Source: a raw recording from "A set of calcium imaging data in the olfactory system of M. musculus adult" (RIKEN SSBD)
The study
In vivo two-photon GCaMP imaging of the adult mouse olfactory system (sensory neuron cell bodies, their axon terminals in glomeruli, and mitral/tufted cells), comparing activity during nasal airflow and during odors at several dilutions.

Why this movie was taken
It is one trial of a concentration series that also includes other octylamine dilutions and a no-odor blank. It films the olfactory bulb of a living, tracheotomized mouse; the GCaMP3 signal is inferred to come from mitral/tufted dendrites in glomeruli. Odor and dilution (octylamine 1:300) are inferred from the file label, artificial sniffing (one cycle per 0.6 s) is also inferred. Stimulus times are not recorded; onset at about 55 s is inferred from sampled trials of the series. Both panels show the same 509 x 24 µm strip (0.66 µm per pixel). Top, gray: fluorescence, lightly smoothed. Bottom: dF/F against the 48-53 s mean, blurred: black no change, red +30%, yellow +80%, white +150% or more, blue -25%, cyan -50%. Each of 207 frames averages 3 scans, 0.106 s apart, covering 48.0-69.8 s of a 73 s recording. No motion or bleaching correction, so tissue movement can also alter dF/F.

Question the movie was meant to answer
Does fluorescence in this strip change during the octylamine trial, and if so when, where, in which direction and with what relation to the sniff cycle?

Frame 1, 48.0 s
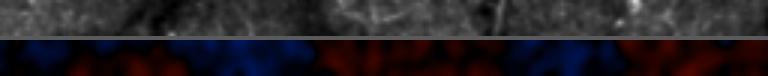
The olfactory bulb here is at rest before odor, with calcium in its glomerular neuropil fluctuating only weakly around baseline. Each glomerulus collects axons from sensory neurons sharing one receptor type. These release glutamate onto the apical tufts of mitral and tufted cells, while periglomerular and short-axon cells shape the output through inhibition. When the tufts depolarize, calcium enters and GCaMP3 brightens. A fall would suggest less tonic activity, probably through inhibition. The fine, mottled fluorescence, with a few brighter spots and thin processes, fits the inferred mitral/tufted dendrites. The darker gaps are probably blood vessels or borders between glomeruli, though this narrow strip cannot outline whole glomeruli.

Octylamine should test which patches its receptors drive and which are suppressed. Airflow matters too: in other work, sensory neurons respond to mechanical pressure as well as odor, so artificial sniffing can pace the bulb without odor. GCaMP3 is slow relative to a 0.6 s cycle, so any sniff rhythm will be blunted.

Now, neighbouring domains tens of micrometres wide sit slightly above or below their own mean, all well under the +30% level. Their roughly glomerular scale could reflect spontaneous or airflow-driven activity, but a single frame cannot separate that from noise or slight tissue movement.

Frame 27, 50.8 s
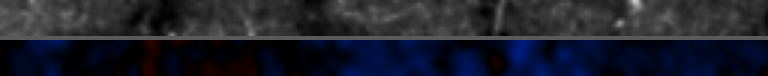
The bulb is still without odor, but its resting activity is rhythmic rather than random, probably paced by the artificial sniffs. The large central domain rises and falls once per 0.6 s cycle, between about -9 and +10%. It is low at 48.4, 49.0, 49.6 and 50.2 s, high at 49.3, 49.9 and 50.4 s, and falling again at 50.8 s. The far-end domain beats at the same period with smaller swings, slightly ahead of the centre. This is expected if each airflow pulse excites sensory terminals and, through them, mitral/tufted tufts. In other work, odor-free airflow alone locks both to the sniff [PMC7378796].

The domain beside the dark gap peaks roughly 0.15 s after the centre, as the centre is already falling, so glomeruli probably differ in sniff phase. A beat in nearly every cycle makes pure noise unlikely. Tissue pulsation could also contribute, but one shared shift should move neighbouring domains together.

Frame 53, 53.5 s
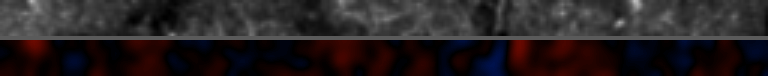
Before the inferred odor onset, the bulb keeps cycling around baseline without a lasting rise, and the case for sniff-paced activity is stronger. The central domain climbs from its dip at 50.8 s to about +10% at 51.7 s, falls below its mean by 52.6 s, returns to about +10% at 52.9 s and is only just above its mean at 53.5 s. Its beat holds a 0.6 s period, as expected if each airflow pulse drives sensory terminals and GCaMP3 partly follows. The weaker peaks near 51.1 and 53.5 s suggest that the drive varies between sniffs.

The domain beside the dark gap is low at 52.1 s and peaks at 51.2 and 53.1 s, later in the cycle than the centre. The far-end domain is already up at 52.1 s while the centre is only leaving its trough, so it runs a little ahead. Differing receptor sensitivity or local inhibition could set such timing. A weak paired loss and gain beside the straight process at 53.5 s looks more like slight tissue shift.

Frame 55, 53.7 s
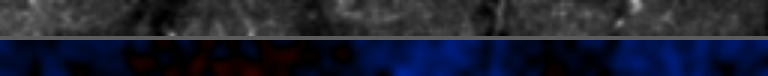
The bulb is entering the low part of its resting rhythm, most likely as excitation from the last airflow pulse wanes and tuft calcium falls. From 53.5 to 53.7 s the central domain goes from just above its mean to about 7% below it. Its side nearest the straight process dips first, and the far-end domain falls alongside it. The domain beside the dark gap instead strengthens slightly at 53.6 s, about one cycle after its 53.1 s high, which supports its later sniff phase.

This is probably not odor-evoked inhibition, since it precedes the inferred onset and the centre makes the same dip every sniff. A loss of under ten percentage points in 0.2 s does not need a focus shift: GCaMP3 signals decayed in just over 200 ms in beating heart cells [PMC4630588]. The central processes soften as the domain dims, so a small axial movement may still add to it. The paired gain and loss beside the straight process also dissolves, more like brief movement than lasting activity.

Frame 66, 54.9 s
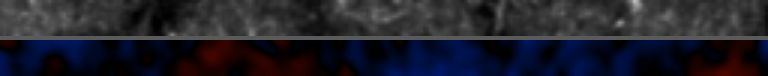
The bulb is still before odor and repeats its sniff rhythm, with glomerular domains peaking in sequence. The central domain is low at 53.7, 54.3 and 54.9 s, one cycle apart. Between these it only nears baseline at 54.1 s but reaches about +5% at 54.7 s, so its drive seems to vary between sniffs. The far-end domain is already up at 53.9 s, before the centre, while the domain beside the dark gap trails it, rising at 54.3 s and again at 54.9 s. Sensory input with differing airflow sensitivity, reshaped by local inhibition, could set this order.

The staggered order favours neural activity over movement, because a single pulsatile shift of the tissue should change neighbouring domains in step. The tissue also moves sideways by only about a tenth of a micrometre. Slight axial movement remains possible, since the central processes look clearer at the peak. The straight process's brief gain at 54.1 s may have that origin.

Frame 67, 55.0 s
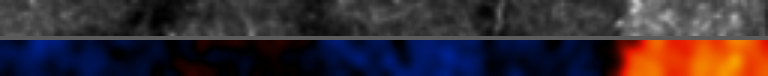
The far-end glomerular domain has abruptly become active, probably as the first octylamine-laden sniff reaches its sensory neurons. Within one 0.1 s step its fluorescence goes from near baseline to about +45% on average, well above any resting swing so far. A synchronous glutamate volley from axons sharing one receptor type could depolarize all the tufts together, opening calcium entry faster than local inhibition can curb it. The domain jumps at this same time at the other octylamine dilutions of the series but not in the blank, so odor rather than airflow is the likely cause.

The rise fills about 95 µm and stops sharply at one border, as expected for a single glomerulus. Neuropil just beyond stays at or slightly below its mean, and the central domain's dip is no deeper than before, so lateral inhibition is not evident. Focus shift alone is unlikely, because the rest of the strip hardly changes.

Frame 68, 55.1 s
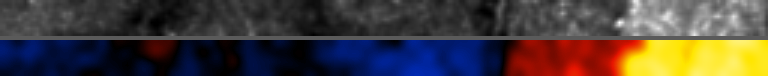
A second glomerular domain is now joining the response, about 0.1 s behind its neighbour. The tissue between the straight process and the far-end glomerulus, roughly 75 µm wide, goes from just below its mean to about +20%, while the far-end glomerulus climbs on to around +80 to +100%. The newcomer rises nearly evenly and stops at the straight process instead of fading with distance, so it is probably a separate glomerulus with its own sensory input, not stray light or spillover from next door. Its receptors may be less sensitive to octylamine and reach threshold later as odor builds up in the mucus.

Its gain is already about twice any resting swing in the strip, although one frame does not yet show that it will last. The central domain is about 11% below its mean, slightly deeper than its resting troughs, so active suppression may be starting but cannot yet be told from its rhythm. The quiet I reported beyond the first glomerulus was, at least here, a delay.

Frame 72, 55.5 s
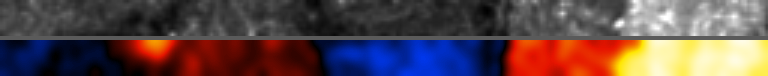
Octylamine input is now firmly established in two glomeruli, while the central domain is probably being suppressed. The glomerulus beyond the straight process, doubtful at 55.1 s, is confirmed: it climbs to about +55% by 55.3 s, then falls back to about +33%. Its neighbour at the far end reaches about +125% and nearly holds there. This fits input that wanes between sniffs next to a strong first volley that keeps tufts depolarized, though slow GCaMP3 decay or saturation could flatten the larger response.

The central domain should have recovered near 55.3 s, one cycle after its 54.7 s peak, but sinks steadily to about -16%, well below any resting trough. That missed peak favours a loss of its sniff drive, either through inhibition by short-axon or periglomerular cells or because octylamine quiets its own sensory axons.

The domain between the dark gap and the centre is briefly excited too, reaching about +15% at 55.4 s, three times its resting peaks, so it probably responds weakly to the odor. A small spot in the dark gap climbs to about +40%, possibly the edge of another responsive glomerulus; its dim baseline exaggerates the percentage.

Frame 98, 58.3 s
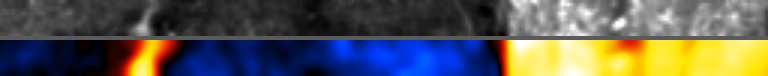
The two driven glomeruli are trading rank while suppression takes hold in the quieter strip. The far-end glomerulus answers every sniff: its peaks decline from about +144% at 55.7 s to +104% at 58.2 s, and between sniffs it drops by 25 to 50 points, to about +67% at 57.8 s. Receptor adaptation or presynaptic inhibition of its axons probably weakens each volley. The glomerulus beyond the straight process also pulses at first, to about +80% at 55.9 and 56.5 s with falls between, then builds to a nearly smooth plateau near +118% by 57.7 s. Its drive seems to have become continuous, or its calcium signal saturated.

The central domain falls to about -20% by 56.4 s and loses its sniff rhythm almost entirely, as expected if its airflow drive has been removed. The straight process dims as well. The domain beside the dark gap loses its brief gain and settles near -9%, also with almost no rhythm.

The gap's early spot stays raised near +35%. A separate structure, a bulb with a thin process that looks like a cell body and dendrite, brightens smoothly from about 56.6 s to above +80%, without following sniffs. So late a rise suggests slow recruitment rather than direct sensory drive; movement into focus is the alternative.

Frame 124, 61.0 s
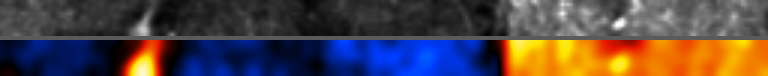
Adaptation is now overtaking the glomerulus beyond the straight process, while its far-end neighbour keeps answering each sniff with a shrinking response. The former slides from about +120% near 58.7 s to +66% by 61.0 s, with only slight ripples at the sniff period. Receptor adaptation or presynaptic inhibition of its sensory axons probably weakens its drive. In a comparable experiment, glomerular habituation to odor came mostly from the sensory neurons themselves [PMC4585128].

The far-end glomerulus swings by 40 to 45 points every 0.6 s. Its peaks sink from +97% at 58.7 s to +80% at 60.5 s, and its troughs from about +52% to +36%. Its tufts therefore gain calcium with each airflow pulse and lose much of it before the next. Focus shift is unlikely, because the adjoining glomerulus does not swing with it.

The central domain stays near -20% with no sniff rhythm, so suppression does not ease as excitation declines. The gap's process holds near or above +100% at its base. A bright spot at the border of the two glomeruli fades more slowly than its surroundings, which may mean that one cell or process keeps more calcium.

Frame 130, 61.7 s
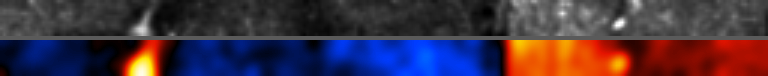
The far-end glomerulus is losing its drive, probably because the odor has ended and its last sniff-timed volley is not followed by another. Its tufts rebound to about +77% at 61.1 s, one cycle after the 60.5 s peak. They then decline through every step to about +17% at 61.7 s, well below the +36% trough before. The drop is uniform up to the glomerular border and halves the signal in about 0.3 s, as expected if calcium is cleared with little new entry. The last volley comes within 0.1 s of this moment at every other octylamine dilution of the series, which favours odor offset over adaptation.

The adjoining glomerulus now follows sniffs more clearly: it dips to about +49% at 61.2 s, regains +63% at 61.5 s, then eases as its neighbour keeps falling. Its sniff phase is later, which suggests separate sensory input and argues against a shared focus shift. The bright spot at the border fades with them. The central domain stays near -20%, so its suppression has not lifted.

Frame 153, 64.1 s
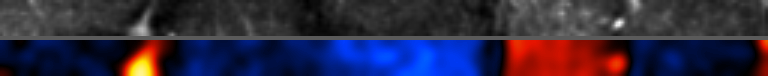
The far-end glomerulus has switched from excitation to mild suppression, while its neighbour keeps following sniffs at falling strength. The far-end tufts reach baseline by 62.1 s, settle near -10% from 62.5 s and show no clear rebound when sniff peaks were due. Falling below baseline suggests inhibition or post-excitatory hyperpolarization on top of the input lost at odor offset.

The adjoining glomerulus peaks once per 0.6 s cycle, at about +64% at 62.1 s, +60% at 62.6 s, +53% at 63.3 s and +45% at 63.9 s, with troughs sinking from about +37% toward +16%. Its peaks come about 0.2 s later in the cycle than its resting ones did. Its receptors may retain octylamine longer, so that each sniff still evokes a delayed response, or its tufts may be inhibited less. The bright spot now rises and falls with this glomerulus.

The central domain stays near -20% even as excitation wanes, so suppression is outlasting its likely trigger. The gap's process dims only slightly. A small gain at the strip's extreme end is probably tissue drift at the edge of the scan.

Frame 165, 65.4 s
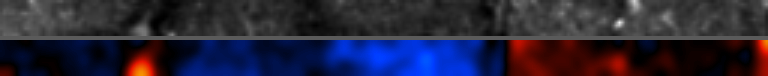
The last strongly driven glomerulus is losing its octylamine response sniff by sniff, while its far-end neighbour is regaining its resting rhythm. The former's tufts peak near +37% at 64.4 s and +32% at 65.1 s, one cycle apart and in step with their earlier peaks. They drop to about +10% by 65.4 s, so each airflow pulse probably brings less sensory input. These falls are about as fast as the far-end glomerulus's own collapse, so calcium clearance alone may be enough.

The far-end glomerulus returns to about baseline at 64.7 and 65.4 s, dipping to about -10% between, on its pre-odor sniff phase. Its suppression is therefore probably lifting, though these swings are small. It now alternates with its neighbour, mainly because the neighbour peaks later in the sniff than it did at rest.

The gap's process clearly fades, from about +100% to +50% at its base, as expected from slow calcium clearance. The central domain stays near -20% without rhythm, so its suppression persists.

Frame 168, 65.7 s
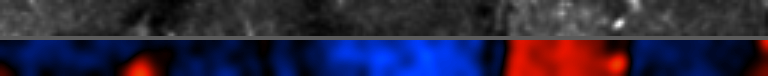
The glomerulus beyond the straight process is answering another sniff. Its tufts lie near +8% at 65.5 s, jump to about +21% within 0.1 s and reach about +24% by 65.7 s, one 0.6 s cycle after their 65.1 s peak. A synchronous volley from its sensory axons would give this fast, nearly even rise up to both borders. Its peak is lower than the +32% of the last sniff, so the sniff-by-sniff decline continues, as expected if residual octylamine is clearing.

The far-end glomerulus slips from baseline to about -5% as its neighbour rises, again in opposite phase. Separate sniff timing explains this, and inhibition from the neighbour could add to it. The opposite changes argue against a uniform focus shift, though finer texture sharpens slightly in the rising glomerulus.

The gap's process keeps fading, to about +30% at its base, consistent with slow calcium clearance. The central domain stays near -20%, without a visible sniff rhythm.

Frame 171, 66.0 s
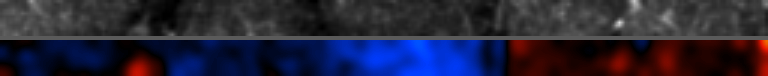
The two formerly driven glomeruli are handing over within a single sniff, with a timing that differs from rest. The glomerulus beyond the straight process loses its gain at every step, from about +24% at 65.7 s to +5% at 66.0 s. Its volley has ended and tuft calcium is clearing, with almost no odor-evoked plateau left beneath the rhythm. Before odor it peaked only slightly after its neighbour, but now it peaks about half a cycle away, so what drives it is probably a delayed, residual odor response rather than airflow alone.

The far-end glomerulus meanwhile climbs from about -5% to +6% by 65.9 s, twenty cycles after its 53.9 s rise before odor. It is now clearly above baseline for the first time since its response collapsed, which supports recovery from suppression with its resting sniff phase intact.

The gap's process fades further. The central domain stays near -20%, so recovery is glomerulus-specific.

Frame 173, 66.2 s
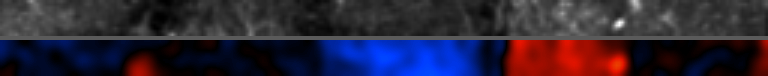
The glomerulus beyond the straight process is answering its next sniff, with drive only slightly weaker than in the last. Its tufts rise from about +5% at 66.0 s to +12% at 66.1 s and +22% by 66.2 s, against +24% one 0.6 s cycle earlier. The rise fills the domain up to both borders and includes the bright spot, as expected from a shared sensory volley. The swing is still larger than any this glomerulus made before odor, and later in the sniff, so residual octylamine probably still adds to each one. Its texture also sharpens, so focus movement may enlarge the swing.

The far-end glomerulus slips back to about baseline, again in opposite phase. The domain beside the dark gap eases from about -6% toward baseline at its usual point in the sniff. The central domain stays near -20%, with only a trace of rhythm. The gap's process changes little.

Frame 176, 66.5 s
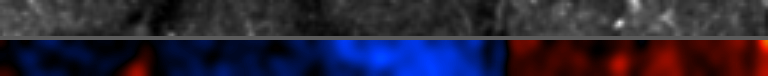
The two formerly driven glomeruli repeat the handover of the previous sniff, so discrete sniff responses now outweigh any lasting odor drive. The glomerulus beyond the straight process holds near +20% until 66.3 s, then falls to about +6% by 66.5 s as its volley ends and tuft calcium clears. The decline takes about as long as the last one.

The far-end glomerulus rises from baseline to about +10%, one cycle after its 65.9 s peak. Its trough stayed at baseline instead of reaching -5%, so its suppression has probably lifted.

The domain between the dark gap and the centre slips back to about -5%, so its easing at 66.2 s was part of a sniff cycle, with its mean still slightly low. The central domain stays near -20%, its suppression unrelieved five seconds after the far-end glomerulus lost its drive.

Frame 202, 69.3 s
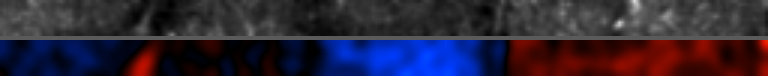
The bulb is settling back to sniff-paced activity, and the glomerulus beyond the straight process loses more of its drive. Its tufts reach about +18% at 66.9 and 67.5 s, +13% at 68.0 and 68.7 s and +9% at 69.3 s, on the same late sniff phase, with troughs at baseline. This steady waning fits residual octylamine being cleared.

The far-end glomerulus beats between about baseline and +8 to +13%, and from about 67.7 s it peaks alongside its neighbour rather than opposite it. This is not its pre-odor phase, so its sniff timing has changed, perhaps through a late, delayed input or altered inhibition; slight tissue drift could add to its raised mean.

The gap's process fades to baseline by 67.9 s but recovers to about +15 to +20%. A similar late rebound occurs at the strongest octylamine dilution, so it is more likely slow activity of the cell than chance movement, although the tissue here has drifted by about half a micrometre. The adjoining domain again swings around a slightly low mean with sniff phase. The central domain stays near -20%, with only a trace of rhythm.

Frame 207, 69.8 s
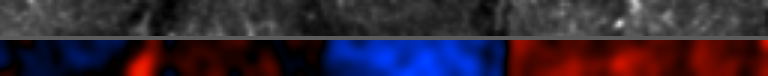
The bulb ends the recording still paced by sniffs, with both formerly driven glomeruli answering one more together. Their tufts sink from about +10% at 69.3 s to baseline by 69.6 s. They then rise to about +12% by 69.8 s, close to one 0.6 s cycle after the last high. The glomerulus beyond the straight process keeps its late phase, and this rise is slightly stronger than the last, so its weakening is uneven from sniff to sniff.

A synchronous sensory volley could produce this rise. The domain between the dark gap and the centre also climbs, from about -4% to slightly above baseline, as it does once in every sniff. Bright spots sharpen, so slight focus movement could contribute.

The central domain stays near -20%, almost without rhythm, far outlasting the odor-evoked excitation. Prolonged inhibition or lost sensory drive is more likely than a focus shift, because the neighbouring domains have recovered in the same plane. The gap's process also remains raised, near +25% or more at its base.

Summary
Sensory axons sharing one receptor type excite mitral/tufted tufts within a glomerulus, and local interneurons shape the output. Before odor (48.0-54.9 s), domains fluctuated by up to about 10% on the 0.6 s sniff cycle: the far-end first, the centre about 0.07 s later, the domain beside the dark gap 0.15 s after that.

At 55.0 s the far-end glomerulus jumped to about +45%, peaking near +144% at 55.7 s. It then answered every sniff, with peaks declining to +77% at 61.1 s, collapsed by 62.1 s, dipped to -10% and returned to baseline near 64.7 s. Its neighbour beyond the straight process joined at 55.1 s, built to a nearly smooth plateau near +120% at 58-59 s, then declined with sniff-timed peaks to about +10% at the end. Adaptation or presynaptic inhibition could explain the decline during odor; odor offset near 61.2 s best explains the collapse.

The domain beside the gap rose briefly to about +15% at 55.4 s, then fell to -9%. The central domain fell to about -20% (deepest patches -25 to -30%), lost its sniff rhythm and stayed there to the end.

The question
Yes. Fluorescence rises abruptly at 55.0 s in the far-end glomerulus and at 55.1 s in its neighbour, with sharp borders. The central domain decreases, clearly from 55.3-55.5 s, and remains low at 69.8 s. A cell-like process in the dark gap brightens from about 56.6 s.

The companion trials support octylamine as the cause: the same glomeruli jump at 55.0-55.1 s at all four dilutions, and the far-end one has its last strong volley near 61.2 s in each. The blank shows neither, but its central domain dips by about 9% from 55 to 61 s and the second glomerulus gains up to about 20%, so airflow or trace odor at the switch contributes a little.

Sniff-period modulation is present before odor, throughout the far-end response and during the decline, but no airflow trace gives its absolute phase. Stimulus times and motion correction are still missing.

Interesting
Adjacent glomeruli followed different courses: one peaked within a second and pulsed with every sniff, the other built over about three seconds into a smooth plateau. They alternated at 64-67 s because the neighbour peaked about 0.2 s later in the sniff than at rest; after 67.7 s they peaked together. At weaker dilutions the neighbour never reached this plateau and kept pulsing, so saturation or continuous drive at high concentration is likely. Imaging sensory axons alongside tufts, with recorded airflow, would separate input from local circuitry.

The central decrease outlasted its neighbours' excitation. It was similar at 1:100, smaller at 1:2700 and smallest at 1:8100, where level and rhythm largely returned, so a focus drift is unlikely. Interneuron inhibition or receptor-level silencing of airflow-driven sensory axons could cause it; inhibitory responses do occur in sensory axons [PMC7335155]. Axon imaging and local GABA receptor block would distinguish them.

The gap's process, probably a cell body with a dendrite, brightened about 1.6 s after onset without following sniffs, faded by 67.9 s, then partly returned. It did so at every dilution but not in the blank, so odor-evoked slow activity is more likely than chance movement. Its cell type is unknown; tracing and a calcium-insensitive marker would identify it.

